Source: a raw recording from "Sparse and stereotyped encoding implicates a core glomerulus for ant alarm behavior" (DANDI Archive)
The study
The authors image odour-evoked calcium in the antennal lobe, the brain's first smell centre, of living ants given alarm pheromones, general odorants or paraffin oil (control). It asks how alarm pheromones are represented across glomeruli and how alike this is between individuals.

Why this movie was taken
It is one of many recordings, from the unilateral alarm pheromone set, and was not chosen for what it shows. A worker 92-99 days into adulthood gets 12% 4-methyl-3-hexanol, an alarm pheromone, from 2.3 to 7.3 s. Olfactory sensory neurons express GCaMP6s (ObirOrco-QF2, 15xQUAS-GCaMP6s; ie1-DsRed also present); their axons brighten as calcium rises. Right antennal lobe; up is lateral, right anterior, though the picture may be rotated or mirrored. Left panel: fluorescence, dim planes brightened. Right panel: largest dF/F among planes against the first two volumes, black 0% or less to white +154%; falls are not shown. Maximum projection of 8 of 33 planes (35-140 µm deep, 15 µm apart), so depth is lost. Sideways movement was corrected per plane; movement or depth drift can still cause speckle, patches or bright edges. 40 volumes, about 1.2 s apart, 0 to 47.18 s; 0.385 µm per pixel.

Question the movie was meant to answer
Does fluorescence in the antennal lobe change around the odour pulse, and if so where, when and for how long?

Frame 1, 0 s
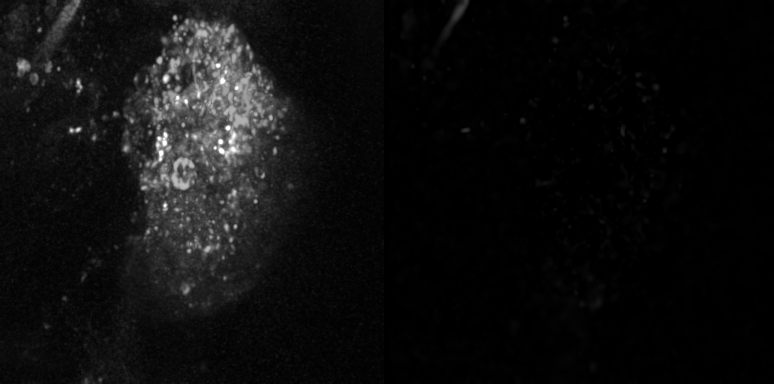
The antennal lobe is at rest, about 2 s before the alarm pheromone arrives. Olfactory sensory neurons in the antenna carry odorant receptors paired with Orco, and their axons run into this lobe. In insects generally, neurons with the same receptor converge on one glomerulus, where they synapse onto projection neurons and local interneurons; clonal raider ants have roughly 500 such glomeruli. GCaMP6s is in the sensory axons, so a rise would report calcium entering the input terminals as spikes arrive, not the output of the lobe. The experiment asks which terminals 4-methyl-3-hexanol recruits. Other work in this species suggests only a few glomeruli respond strongly to alarm pheromones.

Resting GCaMP6s fills the oval lobe with densely packed patches and puncta, probably terminals and axon swellings from several depths, perhaps mixed with autofluorescent granules. One ring with a dim centre fits a glomerulus whose sensory axons end mainly in its outer rim, as is common in Hymenoptera, though a cell could look similar.

No glomerulus-sized patch stands out in dF/F, although this volume is part of its own baseline, so near-zero values are expected. The faint specks and the strand outside the lobe are probably slight movement or noise rather than firing.

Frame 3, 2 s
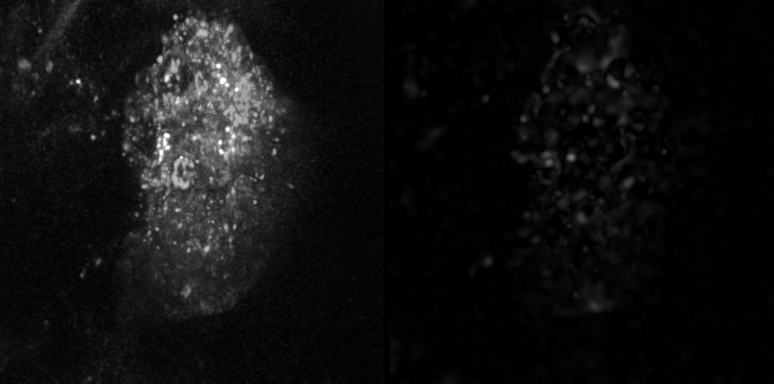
The brain has probably shifted in depth as the alarm pheromone pulse begins (this third volume starts near 2.4 s), so clear odour-driven activity cannot yet be read from the sensory terminals. The tissue was already not quite still: the strand and several bright puncta outside the lobe fade between the first two volumes, before any odour, although dF/F stays low there because both volumes make up the baseline. Now the glomerulus-like ring opens into a C and the strand stays faint. Calcium entry into olfactory axons would not readily alter all of these; tissue sliding through the imaging planes would. The ant may have moved its muscles or gut, perhaps in reaction to the odour or airflow, but neither cause can be seen.

The dF/F rises are weak and scattered throughout the lobe, many as specks or crescents beside dark gaps, which suits displaced edges. A few smoother patches toward the lateral end could be early terminal activation. If so, they should persist or grow during the pulse, keeping a glomerular shape. This is also the first volume outside the baseline, so some apparent increase is expected.

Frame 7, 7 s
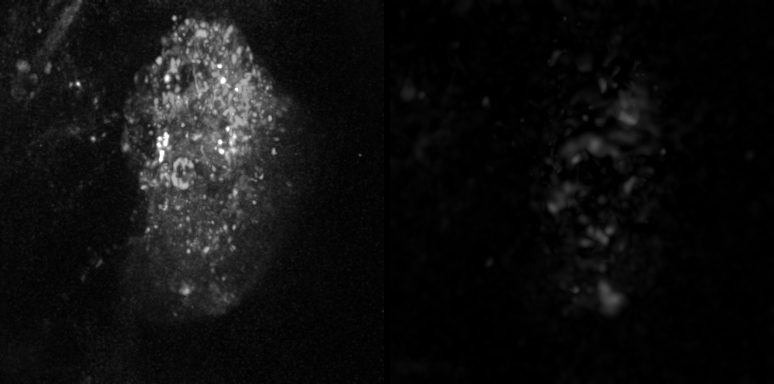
Olfactory sensory terminals in at least one glomerulus, and probably two, begin to respond to the alarm pheromone late in the pulse. The medial patch leads: its raw fluorescence climbs step by step from about 5 s to roughly one and a half times its starting level in this volume, which starts around 7.3 s, as the pulse ends. The anterolateral patch is only now emerging, faintly. Such growth in a compact, glomerulus-sized place suits calcium entering as spikes arrive. The lag could reflect odour delivery or gradual GCaMP6s accumulation; an earlier study with similar odour equipment reports a 3 s delay in redirecting air through the odour vials (PMC11265976), though whether the listed pulse times allow for that is not stated.

A broad arc just lateral to the ring also rises in dF/F from 5 s, but fluorescence in that region as a whole does not increase, so it is more likely displaced structure than activity. The ring itself stays dark.

The brain's movement recurs rather than being a single lasting shift. At 4 s the lobe is almost dark in dF/F, and at 6 s specks return much as at 2 s, so the early lateral patches, gone by 4 s, were probably displacement. The medial patch first appears as a thin crescent along the lobe border at 6 s, so movement adds to its early rise.

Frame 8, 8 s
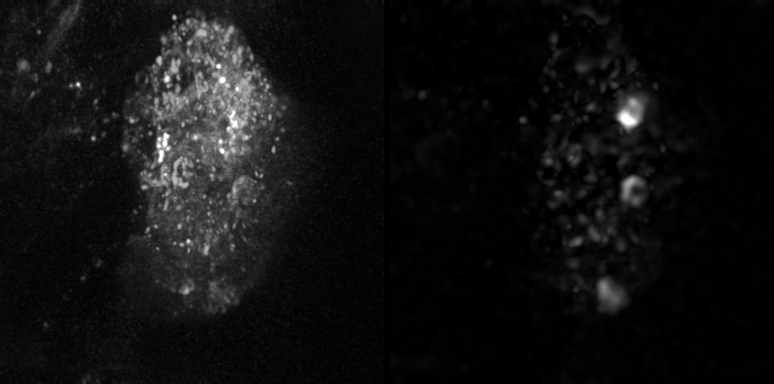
Olfactory sensory terminals in three discrete glomeruli now show a calcium rise, although this volume starts around 8.5 s, about a second after the pulse ended. The anterolateral patch, faint at 7 s, sharpens into a compact glomerulus whose brightest rim nears the top of the dF/F scale. A second glomerulus appears mid-lobe, anterior to the C, as a ring also newly visible in raw fluorescence. Its dim core suits axons that end mainly in the glomerular rim, as labelled receptor axons do in honeybees (PMC4148592), where calcium would enter as spikes arrive. The medial patch keeps growing and its puncta brighten in raw fluorescence, supporting activation there.

Odour reaching the antenna late or lingering, plus slow GCaMP6s accumulation, could explain the lag. A response to odour removal alone is less likely, because the medial and anterolateral sites were already rising by 7 s.

The arc and posterior patch have faded, as displaced tissue would when it moves again. Widespread specks indicate further movement, and a depth shift could exaggerate the new ring; gradual decay in place would favour calcium.

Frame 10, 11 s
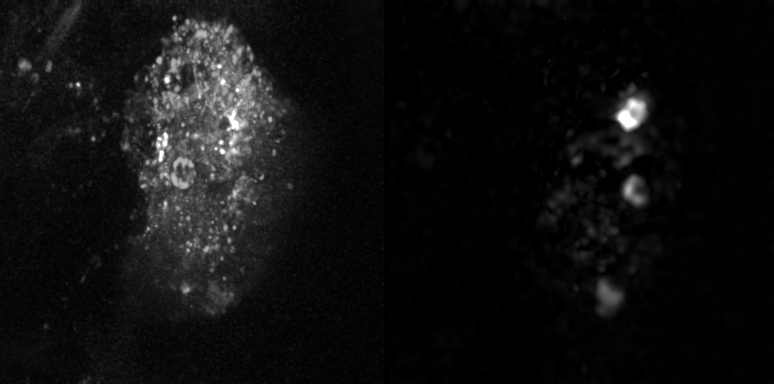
Calcium stays high in the olfactory sensory terminals of three glomeruli well after the pulse, and the case for real activity is now stronger. The brain has moved back toward its starting depth, since the C has closed into its original ring and most specks have faded, yet the anterolateral, mid-lobe and medial glomeruli stay raised in place. Displacement alone should have reversed with the tissue.

The anterolateral glomerulus strengthens from 8 s to a plateau at about 10-11 s, with much of its rim at the top of the scale, so any further climb would be hidden. GCaMP6s decays slowly, but a signal that grows for over 2 s after the listed pulse end implies continued calcium entry, probably from late-arriving or lingering odour. The mid-lobe glomerulus holds roughly steady.

The medial glomerulus peaks near 10 s, when its raw fluorescence more than doubles, the largest proportional rise in the lobe, and then dims. Its puncta light up together within one compact area, as terminals of one glomerulus would. It does the same in another trial of this odour in this ant, which favours a real sensory response; the dimming accompanies the depth return, so part of it may be mechanical.

A faint, smooth band between the two anterior glomeruli has no matching rise in raw fluorescence, so recruitment of neighbours there is unsupported.

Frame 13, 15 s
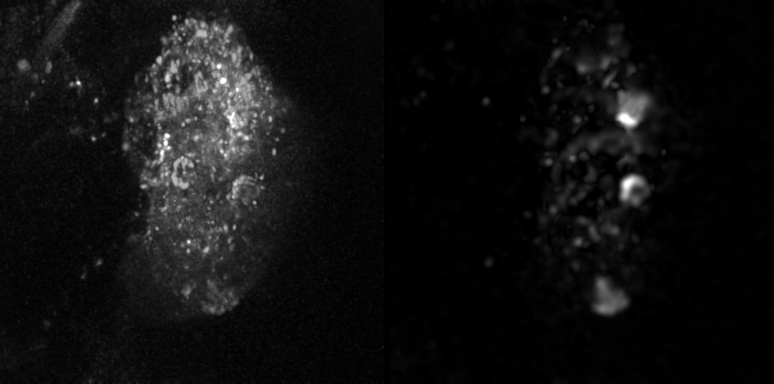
Calcium is probably starting to clear from the sensory terminals of the anterolateral glomerulus, while the mid-lobe glomerulus stays active. The anterolateral rim dims stepwise from 12 s, leaving only its medial edge near the top of the scale. Its decline starts before the large movement at 15 s, which suits fewer spikes, calcium extrusion and slow GCaMP6s unbinding. Its uneven fading may also reflect tilt or a second glomerulus overlapping in the projection.

The mid-lobe ring instead brightens at 12 s and then holds. If this is calcium, its receptor neurons may keep firing at lower odour concentrations, but a depth change could also favour this ring.

The medial glomerulus probably remains active too. It flickers from volume to volume, dim at 13 s and stronger at 15 s, as small alternating shifts carry it in and out of the imaged planes, but its raw fluorescence stays well above its starting level throughout.

The brain is moving again: the ring reopens into a C, and specks and lateral patches return much as at 2 s. The faint band between the anterior glomeruli persists and turns into a sharper arc at 15 s, while raw fluorescence there falls slightly. It resembles the displacement-prone arc at 7 s and gives no support for recruited neighbours.

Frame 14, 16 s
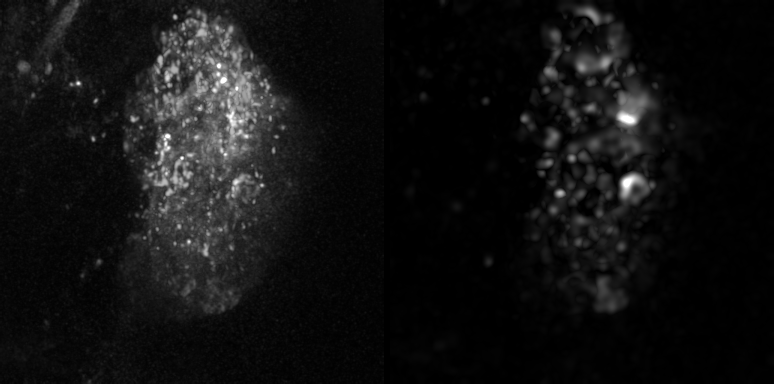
The brain makes its largest excursion so far about 8 s after the pulse, yet calcium probably remains high in the sensory terminals of the two anterior glomeruli. The C, earlier a ring, breaks into puncta, and specks and crescents spread through the lobe and along its lateral rim. So many simultaneous rises fit tissue sliding through the imaging planes rather than broad odour input.

The anterolateral glomerulus keeps only its medial edge bright while its body dims slightly further, consistent with continued calcium clearance, although the depth shift prevents measuring its rate. The mid-lobe ring stays bright on its posterolateral side but weakens anteromedially, more likely a different slice through its rim than a change in firing.

The medial patch fades sharply in dF/F, and its raw puncta dim too, though to about one and a half times their starting brightness rather than to rest. It has risen and fallen on alternate volumes since 10 s, so this dip is probably tissue slipping partly out of plane on top of a glomerulus whose calcium is still raised. The band between the anterior glomeruli also fragments, further weakening any case for recruited neighbours.

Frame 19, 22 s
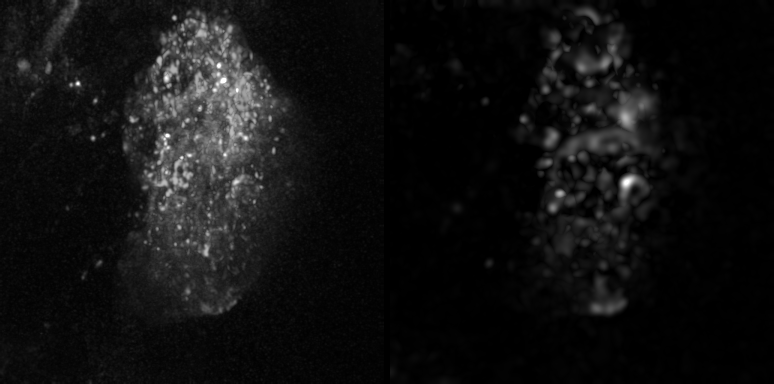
Calcium is clearing from the sensory terminals of the anterolateral glomerulus, while the mid-lobe glomerulus stays active until about 21 s. The anterolateral medial edge dims from near the top of the scale at 17 s to moderate by 22 s, across repeated movements. That steady fall suits declining spike input, calcium extrusion and slow GCaMP6s unbinding. The mid-lobe rim keeps its bright posterolateral side, then weakens at 22 s; its receptor neurons may fire longer as odour dwindles, but one dimmer volume could be movement.

The brain stays displaced from baseline, with the same specks persisting, and jitters on top of that. The medial patch appears at 17, 19 and 22 s yet nearly vanishes at 18 and 21 s, with the raw lobe edge following it. Calcium reported by GCaMP6s would be unlikely to switch this way, so the flicker is tissue moving in and out of plane. Beneath it, both the bright and the dim volumes grow weaker than they were at 10-15 s, so this glomerulus is probably clearing its calcium as well.

The arc between the anterior glomeruli sharpens, but it has tracked displacement before, so recruitment there remains unproven.

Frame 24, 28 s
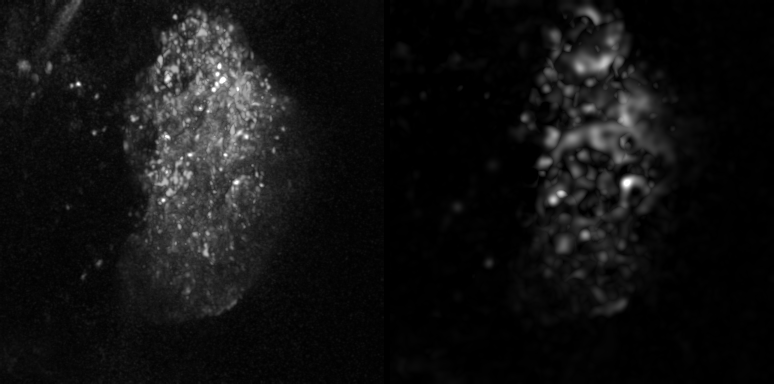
The mid-lobe glomerulus still reads high about 20 s after the pulse, while calcium in the anterolateral sensory terminals probably continues to clear. The anterolateral patch softens to a diffuse glow by 27 s, as expected when spikes wane and GCaMP6s unbinds. It broadens again at 28 s, but so does the neighbouring arc, which suggests displacement rather than new firing.

The mid-lobe rim recovers at 23 s and holds its bright posterolateral hook, so the weakening at 22 s was probably movement, not the start of clearance. Its receptor neurons may fire longer, but the brain is still off its baseline depth, so a rim resting in a new plane could now supply part of this plateau. The raw ring blurs at 28 s, supporting a positional contribution, and in another trial of this odour in the same ant this glomerulus had almost returned to rest by this time.

The arc and lateral patches strengthen together as specks multiply, pointing to growing drift that makes 28 s the most displaced volume so far. The medial patch vanishes at 23 s and returns only faintly, so calcium in those terminals has probably largely cleared.

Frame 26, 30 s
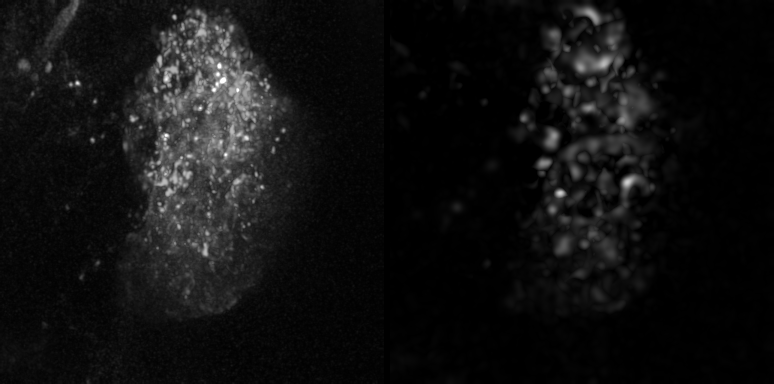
The anterolateral sensory terminals resume their decline and the mid-lobe glomerulus dims clearly for the first time since it recovered at 23 s, but part of this is the brain easing back from its 28 s excursion. The anterolateral patch and the arc beside it change little at 29 s, when the thin crescent on the lobe's medial border disappears, and then fade together at 30 s. As the arc gave no sign of a calcium response, this shared reversal supports displacement, rather than renewed firing, as the cause of the broadening at 28 s.

The mid-lobe hook is still bright at 29 s, then drops to a moderate level at 30 s while keeping its shape. That could be calcium finally clearing from these terminals over 20 s after the pulse, as receptor neurons stop firing and GCaMP6s releases calcium. One dimmer volume was misleading at 22 s, so the fall must continue to count.

The brain has not returned to its baseline depth: lateral patches and specks persist, probably as a mechanical residue.

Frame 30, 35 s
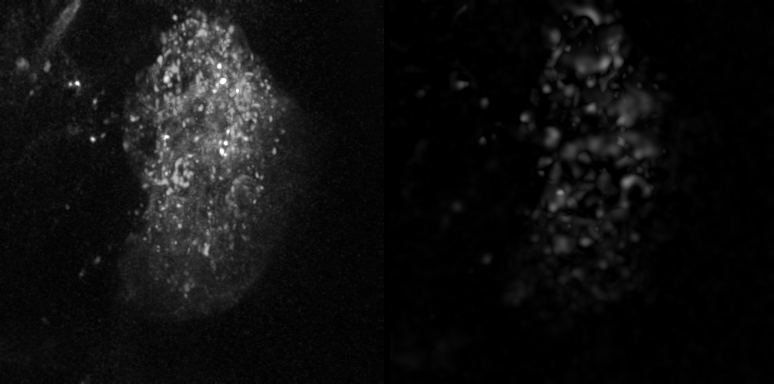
Calcium is probably still clearing slowly from the sensory terminals of both anterior glomeruli almost 28 s after the pulse, though the brain's jitter accounts for some of the volume-to-volume change. The mid-lobe hook dips at 31 s, rebounds at 33 s, falls at 34 s and then holds at a moderate level at 35 s. The fall at 30 s therefore did not continue smoothly, and no clean decay rate can be taken from it. The anterolateral patch steadies at 31-33 s, drops at 34 s with the hook and ends as a weak, diffuse glow, far below its earlier peak.

That drop at 34 s comes while the specks hold their level. At 35 s the order reverses: the specks and lateral patches dim while the two glomeruli barely change. The two fades are thus not locked together, which leaves room for real calcium clearance as receptor neurons fall silent, although a local shift of the rim could do the same. The C stays open and the lobe does not return to its baseline pattern, so some of the remaining hook is probably a displaced rim. The arc breaks into separate patches, giving no new support for recruited neighbours.

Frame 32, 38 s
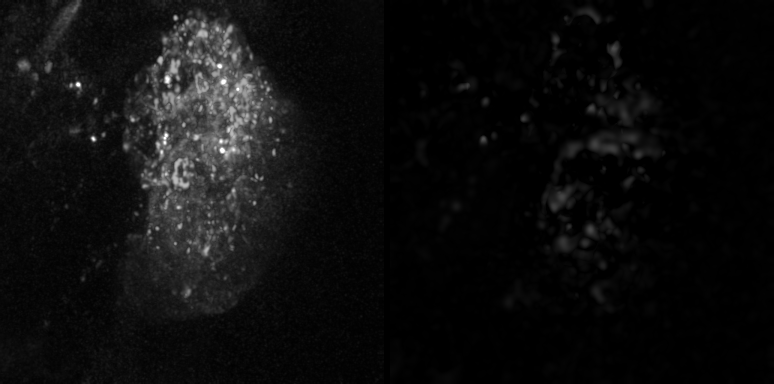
Calcium has probably fallen low in the sensory terminals of the mid-lobe glomerulus, about 30 s after the pulse, although its near disappearance in this volume may be partly mechanical. Its hook shrinks to a small remnant at 36 s, while many movement specks around it persist, and is almost gone at 38 s, when its ring is also hard to find in raw fluorescence. Ending spike input and calcium extrusion are plausible, but the lateral patches, which have followed displacement, collapse over the same two volumes, so the rim could also have left the imaged planes.

The brain slides partway back toward its starting depth: most specks are gone by 38 s, though the C has not cleanly closed. At 11 s, also nearer baseline, both anterior glomeruli were bright. Now the anterolateral one is only a weak, patchy glow, which favours real decay in both.

The arc between them outlasts the specks and extends posteromedially as a thin curve. Such a contour probably marks a displaced tissue boundary, but lingering weak calcium cannot be excluded.

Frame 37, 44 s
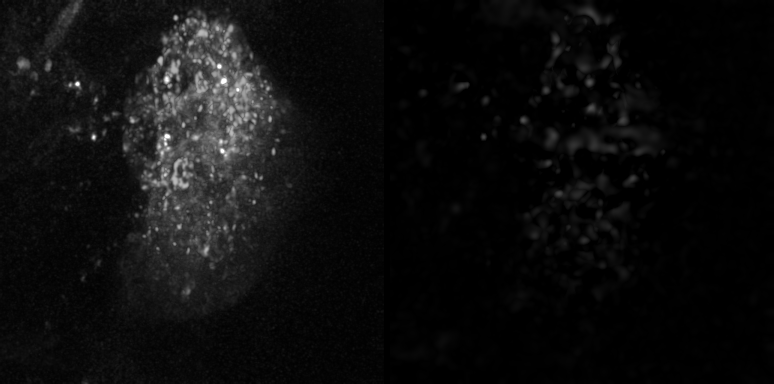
The mid-lobe glomerulus reappears briefly and then fades, showing that its rim was at least partly out of the imaged planes at 38 s. At 39 s the posterolateral hook returns with its ring in raw fluorescence, just as specks and crescents rise across the lobe. New firing over 30 s after the pulse is unlikely to explain so broad a rise, whereas renewed tissue displacement would.

The hook weakens by 41 s while the specks remain strong, then falls further as they collapse at 42 s. By 44 s only a small remnant is left. Its fading ahead of the specks allows some continued calcium clearance, but the timing cannot be separated from depth.

The anterolateral terminals swell to a diffuse glow at 40 s and fade nearly to background by 44 s, far below their peak, so most of their calcium has probably cleared. The arc persists through both phases as a weak band; a displaced boundary remains likelier than lasting recruitment.

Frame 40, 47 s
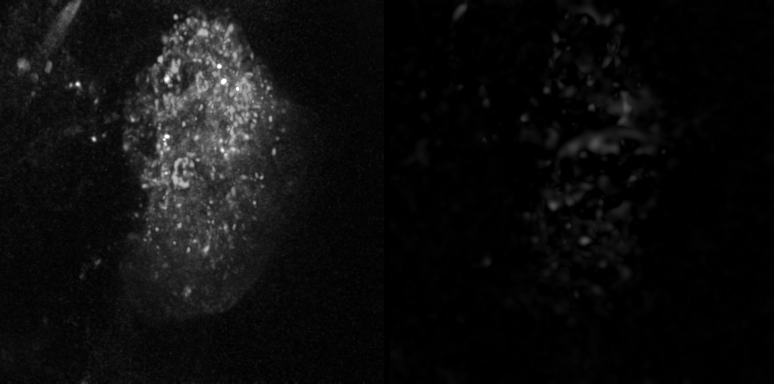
The three glomeruli that responded have nearly returned to rest in this last volume, about 40 s after the alarm pheromone pulse. The mid-lobe hook does not come back, even as specks strengthen again from 46 to 47 s, unlike its return at 39 s. This modestly favours real calcium clearance from its sensory terminals, although its rim could still lie outside the imaged planes. The medial site shows no rise.

The anterolateral site keeps a weak glow, and a narrow streak sharpens there by 47 s. As the specks and the strand outside the lobe rise too, slight displacement is likelier than new firing. The arc outlasts the speck dip at 45 s, so a steady depth offset or weak lingering calcium remains possible; the C is still open.

Overall, the movie supports a late, slowly decaying input response in three glomeruli, emerging around the end of the listed pulse. The anterolateral and medial ones are strongest near 10-11 s, and the mid-lobe one between about 12 and 21 s. Without a paraffin oil control here, its odour specificity is unproven.

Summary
Olfactory sensory neurons carry odour information from the antenna into the antennal lobe. In insects generally, neurons sharing a receptor converge on one glomerulus. GCaMP6s here reports calcium entering their terminals, not the lobe's output. No glomerulus was active before the listed pulse (2.3-7.3 s). The tissue shifted slightly even before it, and from about 2.4 s the brain moved repeatedly, producing widespread specks and opening a glomerulus-like ring into a C. Three glomeruli then responded. A medial one was climbing by 7 s, an anterolateral one emerged at 7 s and rose strongly at 8 s, and a mid-lobe, anterior one appeared at 8 s. All stayed bright at 11 s, when the ring closed again near its starting depth, which supports real calcium. At about 10 s raw fluorescence in the medial glomerulus was more than double its starting level. Another trial of the same odour in this ant lights up the same three places. The anterolateral glomerulus faded from about 12 s and was diffuse by 27 s. The medial one flickered with small movements while declining, and was near rest by 23 s. The mid-lobe rim stayed bright to about 29 s, then fluctuated, shrank and was nearly gone by 47 s, probably through calcium clearance mixed with movement. The arc between the anterior glomeruli and the lateral patches followed movement and do not count as responses.

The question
Mostly answered for place, partly for time. Fluorescence rises in three glomeruli, emerging around the end of the listed pulse. The 8 s frame shows the anterolateral patch, mid-lobe ring and medial patch. The 11 s volume, near the starting depth, shows all three still raised. The anterolateral and medial responses are strongest near 10-11 s and fall to half by about 18-22 s; the mid-lobe one is strongest from about 12 to 21 s and falls to half near 30 s. All are low at 35 s and nearly at rest at 47 s. Duration is uncertain because depth shifts repeatedly altered the signals, the anterolateral peak exceeds the display scale, weak responses could be hidden, and falls are not displayed. Without a paraffin oil control this trial cannot show that the response is specific to this odour. In the same ant, 4-methyl-3-heptanone raised the mid-lobe glomerulus but not the anterolateral or medial ones, so not every stimulus drives all three.

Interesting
1. The anterolateral glomerulus answers this alcohol but not the related ketone, while the mid-lobe one answers both. That resembles two glomeruli described in this species, one of which ("panic glomerulus, alcohol") does not respond to 4-methyl-3-heptanone, and the other of which ("broad") responds more widely (PMC11265976). The match is a guess, moderate to low in confidence, since it rests on position and tuning in single trials. Presenting both odours and paraffin oil repeatedly, with glomeruli matched in three dimensions, would test it. The mid-lobe glomerulus also outlasts the anterolateral one by roughly 8-10 s here, but in the other trial of this odour both fall to half near 21 s, so its long plateau is probably helped by a displaced rim.

2. The strong rise comes around or after the listed pulse end, and does so in other alarm pheromone trials from this ant and other ants. Late odour arrival is the simplest explanation: the earlier study reports a 3 s delay in redirecting air through the vials (PMC11265976), but whether the listed times allow for it is not stated. GCaMP6s accumulation may add to the lag, and an off response is less likely because the first rises precede the strong one. Measuring odour at the antenna with a photoionisation detector while varying pulse length would settle it, because an off response should follow odour removal.

3. The mid-lobe response forms a rim around a dim core, suggesting that sensory input is concentrated peripherally, as labelled receptor axons are in honeybees (PMC4148592). Confidence is moderate, because depth shifts changed the ring's shape. High-resolution imaging of labelled axons with a synaptic stain, and calcium imaging in projection neurons, would test where input and output meet.

